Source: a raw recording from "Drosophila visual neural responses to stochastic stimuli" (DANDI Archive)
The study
The authors imaged motion-detection neurons in the optic lobe of living fruit flies viewing visual stimuli, and altered ion channel expression in single cell types to ask how input timing sets the speed tuning of motion detection. T4 cells respond to moving light edges and T5 cells to dark edges.

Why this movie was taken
It is one recording of many, from a female fly whose label (T4T5_GC6f_Mi4) indicates a genetic control: Mi4 driver, no manipulation. T4 and T5 carry GCaMP6f, which brightens as calcium rises (two-photon, 930 nm). Left: fluorescence. Right: dF/F against each pixel's 25th percentile in the clip, black -83.8% to white +361.3%. The clip covers 0 to 59.69 s, the first 780 of 12762 raw frames, 4 averaged per frame (about 0.31 s), assuming 13 Hz; the series header says 3 Hz, taken to be an error. Averaging and smoothing hide fast changes. Frames appear already motion-corrected; 44 raw frames were moved back, so black margins and jumps can occur. Stripes or uniform flicker are probably stray stimulus light. The stimulus during the clip and the scale are not recorded; the view may be rotated or mirrored. The clip was not chosen for its content.

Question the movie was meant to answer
How does calcium in T4 and T5 neurons behave over time and space during a visual-stimulus session in a control fly?

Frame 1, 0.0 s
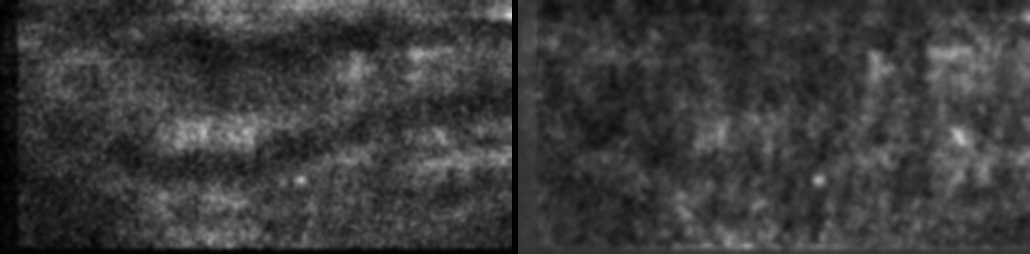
The tissue is a fly optic lobe in which T4 and T5 neurons carry GCaMP6f, and the roughly parallel bright bands separated by dark gaps are probably their axon terminals stacked in layers of the lobula plate. In other work, T4 dendrites in the medulla compare signals from neighbouring columns for moving light edges, T5 dendrites in the lobula do so for dark edges, and both types send axons to one of four lobula plate layers according to preferred direction. Each terminal's calcium therefore reports local motion in one direction, although T4 and T5 share the same indicator and cannot be told apart here. Mi4, a medulla neuron that provides delayed inhibition to T4, is presumably unmanipulated in this control, so timing of the T4 inputs should be normal.

At the start the population is mostly near its resting calcium, with modest, patchy elevation. The dF/F view stays near or below baseline over much of the tissue, while a few spots within the bands, more of them toward one end, sit above it. Some of the fluorescent bands hardly stand out in dF/F, so their brightness mainly reflects dense labelled neurites. Single-frame noise limits confidence in the weakest patches, and no stimulus can be inferred yet.

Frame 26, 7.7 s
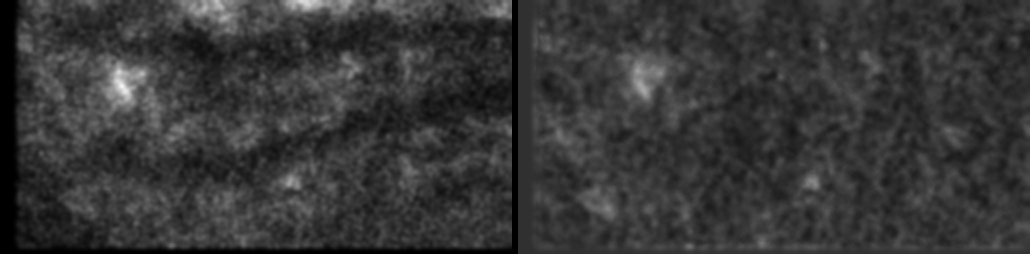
Small groups of T4/T5 neurites are taking turns to raise calcium, each over a patch covering only part of a layer, while most of the population stays near baseline. The patches that were elevated at the start have largely faded. By 1.2 s two neighbouring bands lit up in spots, and a compact spot in the middle band, toward the end of the first patches, was active twice, at 1.8 and 3.4 s. From 3.1 to 4.9 s a thin curved neurite at the opposite end, bordering the bands, was raised; its shape suggests an axon or a group of axons entering the layers. At 4.9-5.5 s a stronger cluster was active in the lower band with a weaker one in the band above, both largely gone by 6.5 s. Now a different group is active in the middle band near that same end. A small spot in the lower band may be the same terminal seen at 0.0 s, active again.

Such short, scattered transients fit retinotopic axons each driven by local motion, probably as a changing pattern crosses their receptive fields, though spontaneous activity is possible. Some below-baseline signal in the first frame probably reflected tissue displacement rather than low calcium.

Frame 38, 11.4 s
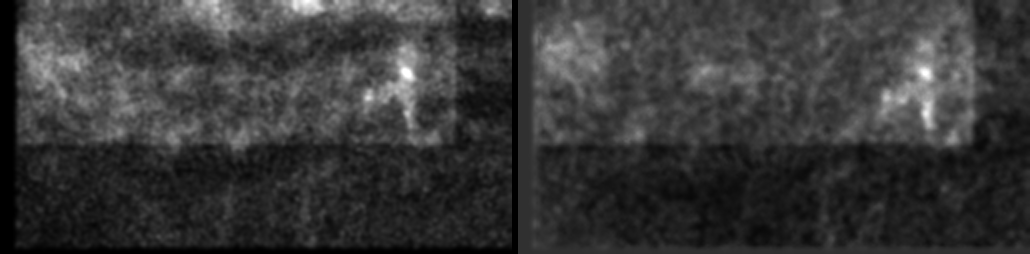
One T4 or T5 axon, or a few overlapping ones, is now strongly active near one end of the middle band. Its calcium first rises visibly above baseline at 9.8 s, is strong by 10.5 s and is still high now, spreading along a bright swelling, a side branch and a thin process reaching into the dark gap below. The thin process reaches its high level later, at about 11.1 s. This shape suggests a terminal arbor with its incoming axon, supporting the axon-terminal reading of the bands. The slow build could reflect sustained motion drive or repeated responses summing in GCaMP.

Its neighbours are on different schedules. The group active at 7.7 s gave way to an adjacent patch by 8.3 s, spots in the lower band flared at 8.9 s and were gone by 9.5 s, and a spot in the gap beside the arbor switched on at 10.2 s, peaked at 10.5 s and had faded by 11.1 s. A diffuse patch is now brighter at the opposite end.

The sharply bounded dark area is missing data from frame realignment, not a calcium drop, so the lower band cannot be read here.

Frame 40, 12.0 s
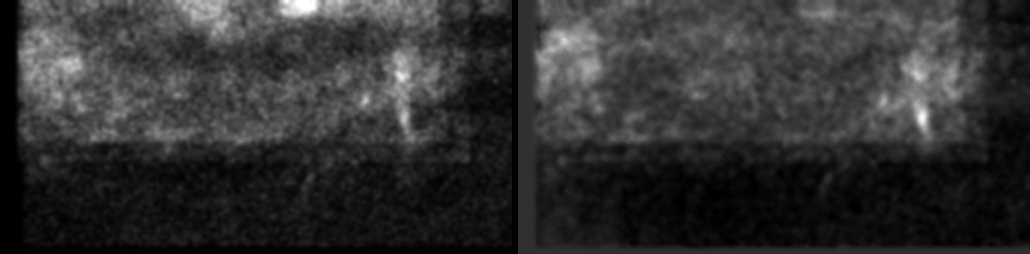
The active T4/T5 arbor is starting to quiet, but unevenly. Its bright swelling loses about a third of its signal within 0.6 s and its side branch dims slightly, while the thin process in the gap keeps nearly all of its calcium signal. A thin neurite usually clears calcium at least as fast as a swelling, so simple decay fits poorly. The process may still be receiving calcium entry or may belong to a second, overlapping axon, which weakens the single-axon reading. Its prominence in dF/F partly reflects dim resting fluorescence. The tissue is also displaced here, so a small focus shift could dim the swelling without any calcium change.

Neurites just beyond the arbor become active by 11.7 s and remain so, while the diffuse patch at the opposite end strengthens and a weak mid-band patch fades. Activity is therefore still passing between separate local groups, consistent with retinotopic drive. The lower band remains unreadable.

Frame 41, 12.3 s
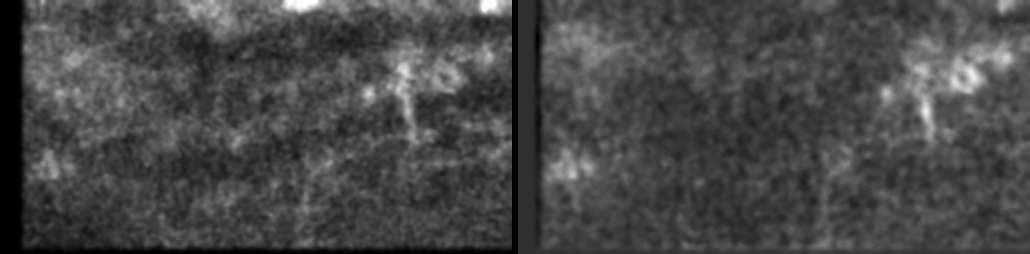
Activity near the arbor is spreading to the T4/T5 neurites beside it. A cluster with a ring-like outline now matches or exceeds the thin process in dF/F, with weaker activity reaching the edge of the view. The ring probably outlines branched terminals around an unlabelled core. Its onset cannot be timed, because realignment had cut off part of this area at 12.0 s.

The thin process holds its high signal almost unchanged, so its calcium is outlasting the swelling's peak. The swelling itself remains clearly elevated, at about two thirds of its peak, and a spot beside it is brighter, so the arbor is losing calcium slowly rather than shutting off, and part of the dimming at 12.0 s may have been displacement or blending with missing data.

The lower band is readable again. A compact group at its far end is active, while the diffuse patch above it has weakened. A faint neurite crosses the lower band, perhaps an axon passing between layers. Separate groups still keep their own schedules, as local motion drive would predict.

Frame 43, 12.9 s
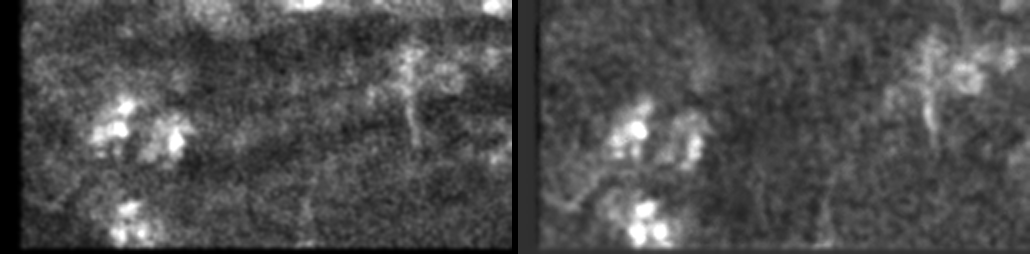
Three groups of T4/T5 terminals have switched on in quick succession near the end of the bands opposite the arbor. The first, in the middle band, goes from near baseline to strongly active by 12.6 s and stays high. By 12.9 s an adjacent group in the same band and a third in the lower band have joined it. Each rises as a cluster of discrete swellings, as expected for calcium entering presynaptic boutons, and much faster than the arbor's earlier build-up. The landmarks hardly move, so displacement is an unlikely cause.

The sequence within the band could reflect an edge crossing neighbouring receptive fields, though two groups cannot establish a direction. If the bands are separate layers, their near-coincident activity suggests mixed local directions or some response to flicker.

A thin neurite near the lower group also emerges, probably an axon. The lower-band group active at 12.3 s has faded by 12.6 s, while the ring-like cluster peaks then and is now declining, so it outlasted its neighbour's swelling only briefly.

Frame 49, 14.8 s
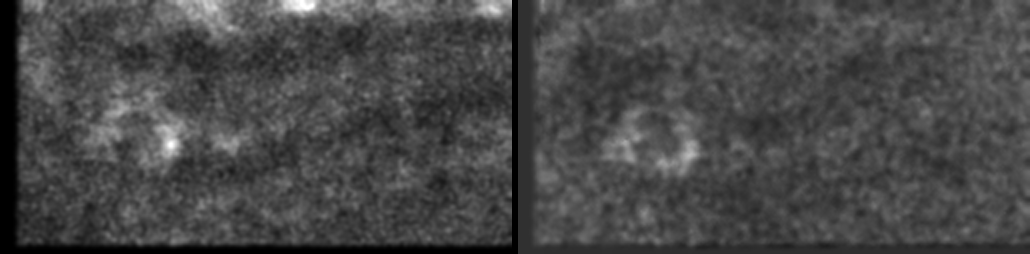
The T4/T5 terminals at this end pass through a brief relay and then quiet together. In the middle band, the first group falls while its neighbour rises, peaking around 13.2-13.5 s. In the lower band, activity spreads and then shifts the same way along the layer, toward the arbor's end. This strengthens the idea of one feature crossing neighbouring receptive fields. The diffuse background, which rises equally in dim and bright tissue and so is probably stray display light, climbs from about 8 s and levels off near 13 s, as the relay peaks. In other flies of this dataset the background rises, and terminals respond, at about the same time, so the relay is probably evoked by a brightening display, perhaps a moving light edge, which would favour T4. If the bands are layers with different preferred directions, the shared shift is not purely direction-selective, and the feature's brightness change may also contribute.

Calcium then clears over about a second, with one side of the neighbouring group staying high longest. That is slower than the onset, as expected for calcium extrusion plus indicator unbinding after strong entry. The arbor's thin process and ring-like cluster are also back near baseline.

By 14.8 s only a weak, wider ring remains, including faint renewed signal toward the first group. That could be a small second response or a slight focus shift.

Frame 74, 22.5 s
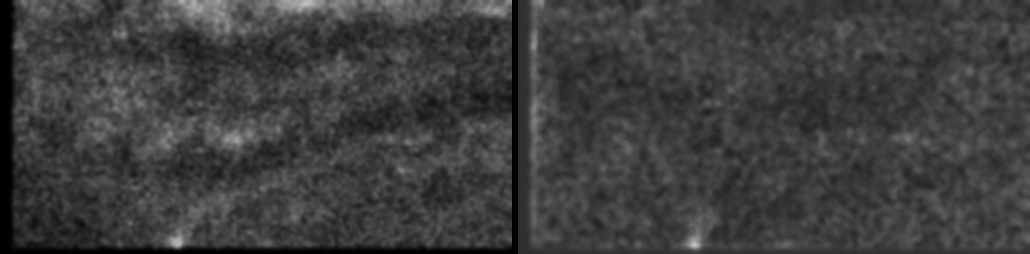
The T4/T5 population stays mostly near baseline, with only brief, weak local responses replacing the earlier relay. Diffuse stray light stays high and steady until about 21.5 s, so the display probably offers little changing brightness to drive these cells. The ring of terminals is largely gone by 16.0 s, while a short neurite in the lower band near the arbor's end is briefly elevated. After a quiet moment at 17.2 s, terminals at the site of the first 12.6 s group rise modestly, peak at 18.8 s, fade by 20.0 s and rise weakly again at 21.2 s. The same retinotopic site may therefore be driven repeatedly, though a slight focus shift could contribute. A thin neurite at the arbor's end is also faintly active at 20.0 s.

A compact spot at the outer border of the lower band appears at 20.3 s, as a short neurite in the middle band briefly brightens, and builds to a strong signal by 21.8 s that remains now. A faint process runs from it into the band, suggesting an axon entering the layer, with calcium raised mainly at the spot and just beside it. Because it sits at the realigned edge, tissue moving into view could explain part of this rise. Weaker stimulus drive or spontaneous activity could both produce this sparse pattern.

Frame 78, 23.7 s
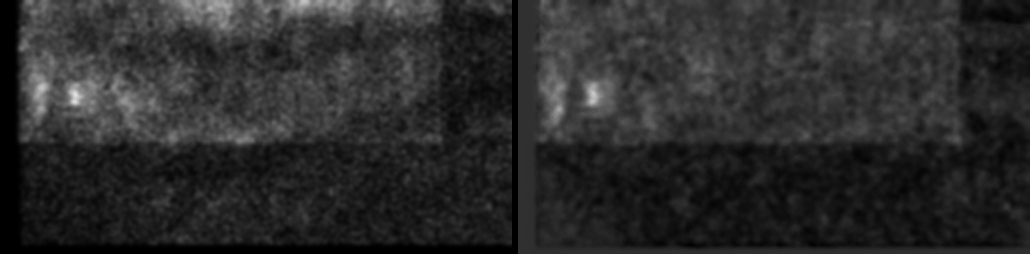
A pair of T4/T5 terminals at the extreme end of the middle band, the end nearer the border spot, has switched on strongly while most of the population stays quiet. After a faint flicker at 22.8-23.1 s, calcium jumps by 23.4 s in two clusters of swellings joined by a thin arch. That shape suggests boutons on one branching axon, though neighbouring axons driven together would look similar. By 23.7 s the inner cluster stays high while the outer one dims and blurs, and neurites farther along the band begin to rise weakly. This fits local motion drive that may be spreading to adjacent retinotopic sites, but spontaneous activity remains possible. A small realignment accompanies the jump, so a focus shift could add to it.

The border spot weakens by 22.8 s and is gone by 23.1 s with little frame displacement, supporting real calcium clearance there. The lower band is now unreadable because realignment left data missing.

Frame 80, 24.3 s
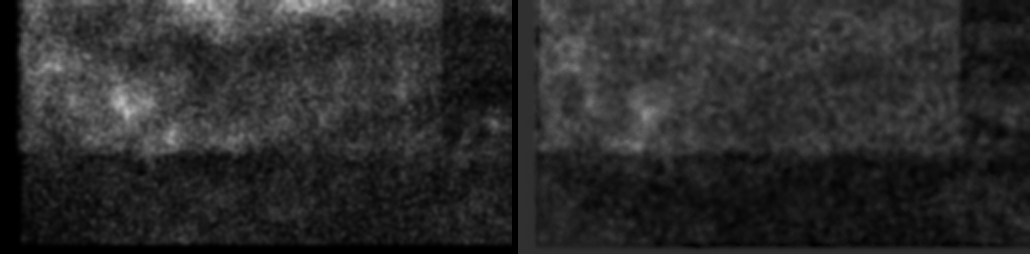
Activity in the middle band has moved off the T4/T5 terminals at its extreme end and onto neurites farther along. By 24.0 s the inner cluster is shrinking and dimming, while the neurites that were only weakly raised at 23.7 s become a clear forked process, probably a branching terminal. By 24.3 s the end pair is almost back to baseline; the third group is still elevated but weaker and more diffuse, and a smaller spot appears beside it at the band's border.

This supports the idea that drive is spreading to adjacent retinotopic sites, as a moving feature would produce, although one short sequence cannot exclude spontaneous activity. The pair's decline, within about 0.6 s, is faster than the clearance after the earlier relay. Tissue displacement and mixed-frame averaging probably exaggerate it and blur the fork, but the upper band changes far less, so some calcium loss is likely real. The lower band remains unreadable.

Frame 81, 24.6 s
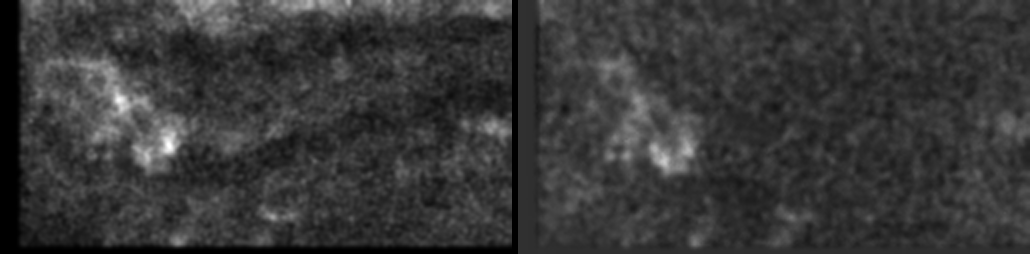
The strongest T4/T5 activity now lies in a horseshoe-shaped cluster of swellings, a step farther along the middle band from the end pair. A dimmer oblique process and two small boutons beside it are also raised, so this may be one branching terminal or several overlapping axons responding together. After the end pair and then the forked neurites, this is a third site in the same direction. The cluster matches the neighbouring group that peaked at 13.2-13.5 s, so the same terminals have been reached again, and from the same side. Diffuse stray light has been falling since about 21.5 s, and in other flies of this dataset terminals also respond as it falls, so the sequence is probably evoked by a darkening display, perhaps a moving dark edge. That would favour T5 here and T4 in the earlier relay, or one cell type responding to both. The order is less certain than it looks because missing data hid part of this cluster at 24.3 s. The spot I placed at the band's border then lay at the edge of the missing data and was probably this cluster's exposed part.

The lower band is readable again and mostly quiet, with a weakly raised curved neurite and small spots near its outer edge. Their onsets cannot be timed, so they cannot be linked to the middle-band sequence.

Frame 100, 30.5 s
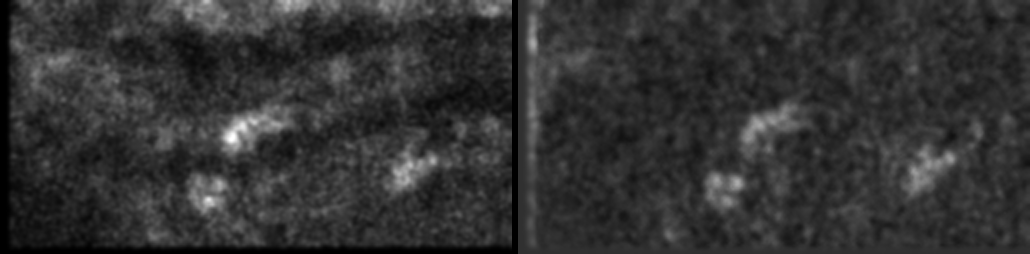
After the relay in the middle band, the T4/T5 population falls almost silent, then three separate groups of terminals switch on. The horseshoe cluster has largely cleared by 25.5 s, when a weaker process slightly farther along is raised. That extends the sequence one step, but terminals near the band's extreme end are also weakly active again, so a single feature sweeping one way does not explain everything. A spot at the lower band's outer edge brightens briefly and is gone by 26.5 s.

By 28.6 s nearly all terminals are near baseline, and diffuse stray light has been low and steady since about 26 s, as expected if the display had stopped changing. A lower-band group nearer the arbor's end then rises by 29.5 s and peaks as an elongated cluster at 29.8 s. It has lost about half its signal by 30.5 s, when a second lower-band group has become a compact ring of boutons and a curved neurite in the middle band is strongly active. Activity therefore passes between distant sites within about a second. These sites probably represent different parts of the visual field, so several local features or a patterned stimulus could drive them. The stray light shows no change here, so spontaneous activity remains possible.

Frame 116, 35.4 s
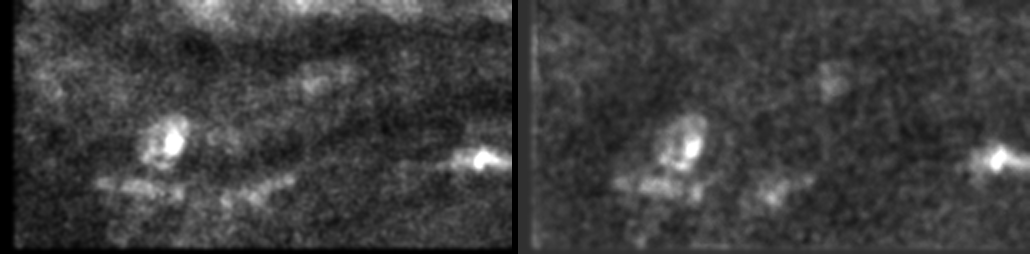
The T4/T5 population moves from scattered moderate responses into two of the stronger local responses so far. The elongated lower-band cluster has faded by 31.4 s, while the ring weakens and other terminals between them switch on, as do boutons farther along the middle band. The curved neurite dims by 31.7 s and is strong again at 32.6-32.9 s, suggesting its site is driven twice. A thin process briefly links it to the ring, perhaps an axon passing between layers.

By 33.8 s most terminals are quieter, but a lower-band group near the faded cluster becomes very active. Activity then shifts along the layer toward the arbor's end over about 1.6 s, fitting a feature crossing adjacent receptive fields, although motion blur may exaggerate the step at 34.5 s.

Lower-band terminals beneath the middle band's other end switch on by 35.1 s, and between then and 35.4 s a ring of swellings just above them rises sharply, strongest on one side, with a further lower-band group. The ring matches the horseshoe seen at 24.6 s and the group of 13.2-13.5 s, so the same terminals are now active for a third time. Diffuse stray light is rising again, as it was before the 13 s relay, so a brightening display probably drives this response too; several features or patterned drive still fit the scattered sites.

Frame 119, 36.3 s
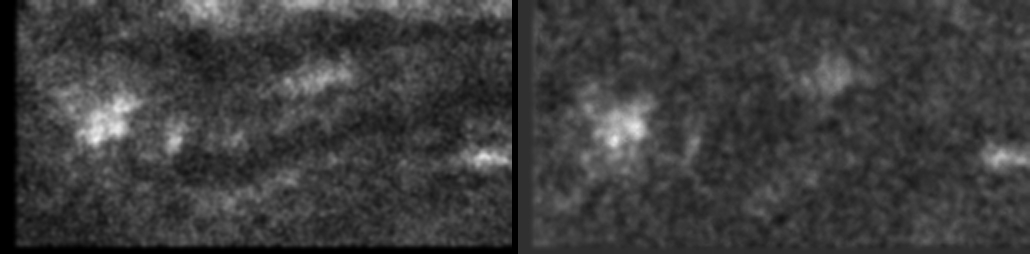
Activity in the middle band passes from one T4/T5 terminal group to the next within about 0.6 s. The ring is still strong at 35.7 s as terminals beside it, toward the nearer end of the band, begin to rise weakly. By 36.0 s those neighbours form a cluster of intensely active boutons while the ring dims, and a thin oblique process leads away from the cluster, probably its axon. These are the same two sites that lit up at 12.6-13.5 s, but in the opposite order: then activity moved toward the arbor's end, now it moves away. A feature crossing the same receptive fields the other way would do this. If both responses come from one layer, its terminals are not silent to motion in the reverse direction; alternatively, axons with opposite preferences overlap here.

By 36.3 s the cluster has weakened and the ring is close to baseline. Bouton detail blurs at the same moment, so tissue movement probably exaggerates this last drop, but the ring's earlier dimming occurs while boutons are sharply resolved.

Elsewhere, the lower-band group beneath the ring fades by 35.7 s, its neighbour peaks then as two boutons and clears by 36.3 s, and an upper group rises and starts to decline. The group at the opposite end fades more slowly, consistent with independent local drives.

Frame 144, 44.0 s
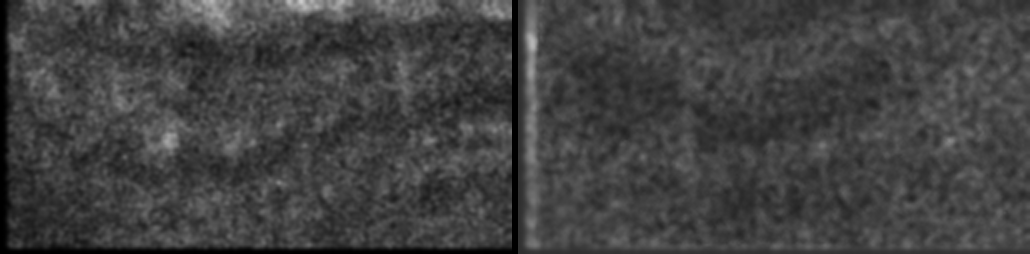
The T4/T5 population completes one more step of the middle-band handoff, then settles into a quiet spell broken by small local responses. Terminals at the nearer extreme end switch on at 36.6 s and are strongly active at 36.9-37.5 s as a hook of swellings, brightest at the edge of the view, while the intense cluster fades. Ring, cluster and hook thus light up in order along the band, away from the arbor's end, as diffuse stray light completes its rise at about 38 s. The order is opposite to the relays at 12.6-13.5 and 23.4-25.5 s, strengthening the case for a feature now crossing the same receptive fields the other way. The opposite-end group dips at 37.2 s and is strong again at 37.5 s, so it probably received renewed drive rather than simply clearing slowly.

By 38.8 s nearly all these terminals have cleared, after one lower-band bouton flashes at 38.2 s. A weak lower-band spot follows at 40.0 s. Terminals at the extreme end then rise again at 40.3-41.2 s, before the neighbouring cluster responds at its earlier site at 41.5 s: a weak inward step under steady stray light. A compact lower-band bouton with a faint ring above it is active at 42.8 s. By 44.0 s almost everything is at baseline; the remaining fluorescent spots barely register in dF/F, so they probably reflect dense label. Weaker stimulus drive or sparse spontaneous activity would both fit.

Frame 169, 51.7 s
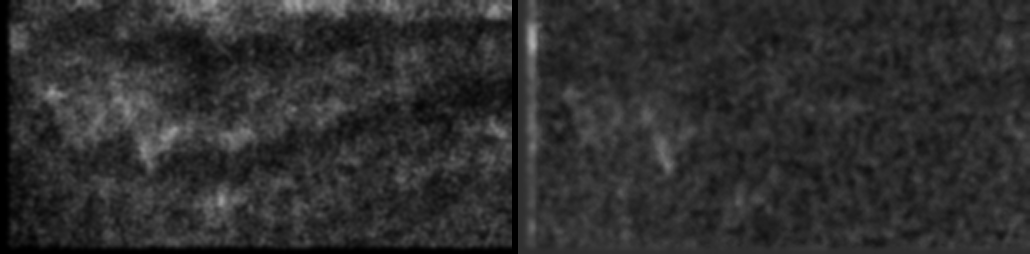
The quiet T4/T5 population gives way to a relay that runs outward along the middle band and then partly back. Weak spots near the arbor's end at 45.2-46.5 s come first. At 47.1 s a curved neurite at the ring's site lights up, and by 47.4 s it is strong, with lower-band terminals beneath it; both have faded by 48.0 s. Activity then appears at the nearer extreme end, where a compact bouton, faint since 47.1 s, stands out at 48.0 s and is joined by 48.6-49.2 s by a strongly active cluster of swellings around a dimmer core. By 50.5 s the cluster is fading, although its outermost swelling brightens again briefly at 50.8 s, and a thin process with a side branch switches on beside the ring's site, with a patch in the lower band. Now only the process stays weakly elevated, reaching into the dark gap below like an incoming axon. It lies at the other end of the band from the arbor of 11.4 s, so it is a different axon.

The outward step matches the order at 35.4-37.5 s, and the late process shows a weaker inward return, so a single one-way feature is not enough. Diffuse light, uniform across dim and bright tissue and so probably stray display light, is steady until about 46.5 s and then falls until about 51 s. In other flies of this dataset terminals also respond as it falls, so a darkening display, perhaps a dark edge, probably evokes the main sequence.

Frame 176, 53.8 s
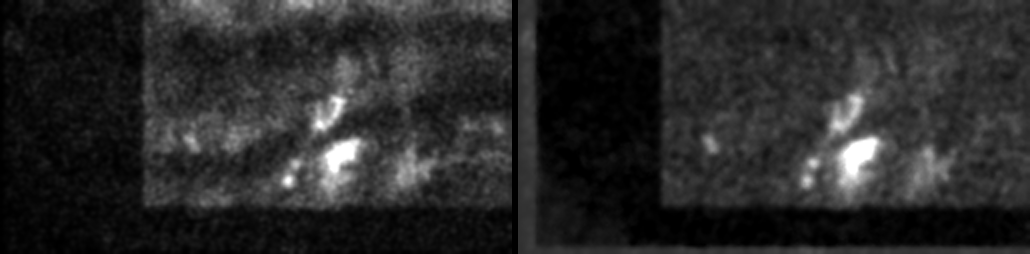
Terminals in the lower band go from silence to one of the clip's strongest T4/T5 responses within about 0.6 s. The thin process lost its calcium signal by 52.0 s, and the population then stays near baseline until 53.2 s. At 53.5 s two neighbouring lower-band groups rise moderately, with faint activity above them in the middle band. By 53.8 s the group farther from the arbor's end, initially the slightly weaker one, saturates the dF/F display, while the other stays modest. Two boutons beside it and a hook-shaped neurite at the middle band's inner edge have also switched on; a faint link between them could be an axon passing between layers.

The shift away from the arbor's end fits a feature crossing adjacent receptive fields, and nearly simultaneous activity in both bands suggests shared local drive. Diffuse stray light is low and steady, so no overall brightness change marks this response and spontaneous activity remains possible. The large realignment at 53.8 s means a focus shift could exaggerate the jump, but the rise had already begun before it. Missing data hides the outer lower band and the thin process's end of the tissue.

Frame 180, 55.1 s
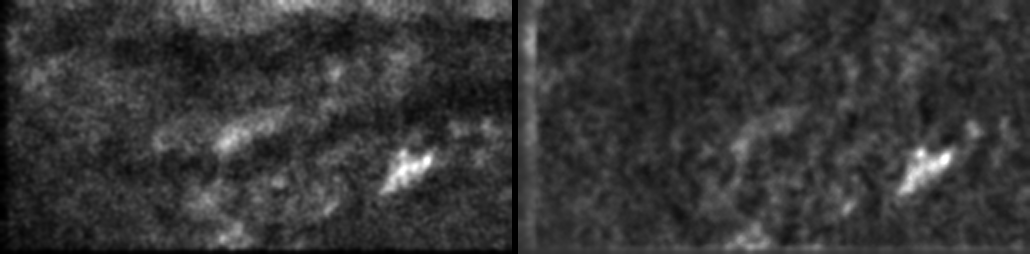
Calcium clears from the strongest lower-band T4/T5 group over about a second, while the neighbour that had stayed modest becomes the main active site. The strong group is already shrinking to discrete swellings at 54.2 s and is well down by 54.8 s, reaching near baseline at 55.1 s. The two boutons beside it hold their signal until 54.5 s, so they are probably a separate axon or received later drive. The middle-band hook breaks into fading spots as others appear briefly farther along, and a string of boutons at the arbor's end of the lower band flashes at 54.5 s.

The neighbour dims to a thin oblique process by 54.5 s, then rises sharply through 54.8 s to a bright, elongated cluster of swellings at 55.1 s. This is the site of the elongated cluster seen at 29.8 s. It probably received a second drive, although different axons at the same site could be responding. Activity has thus moved back toward the arbor's end, so the one-way feature I suggested at 53.8 s is not enough. A reversing or repeated stimulus would fit, as would spontaneous activity. Realignment shifts could exaggerate the last changes, but the clearance began before the largest one.

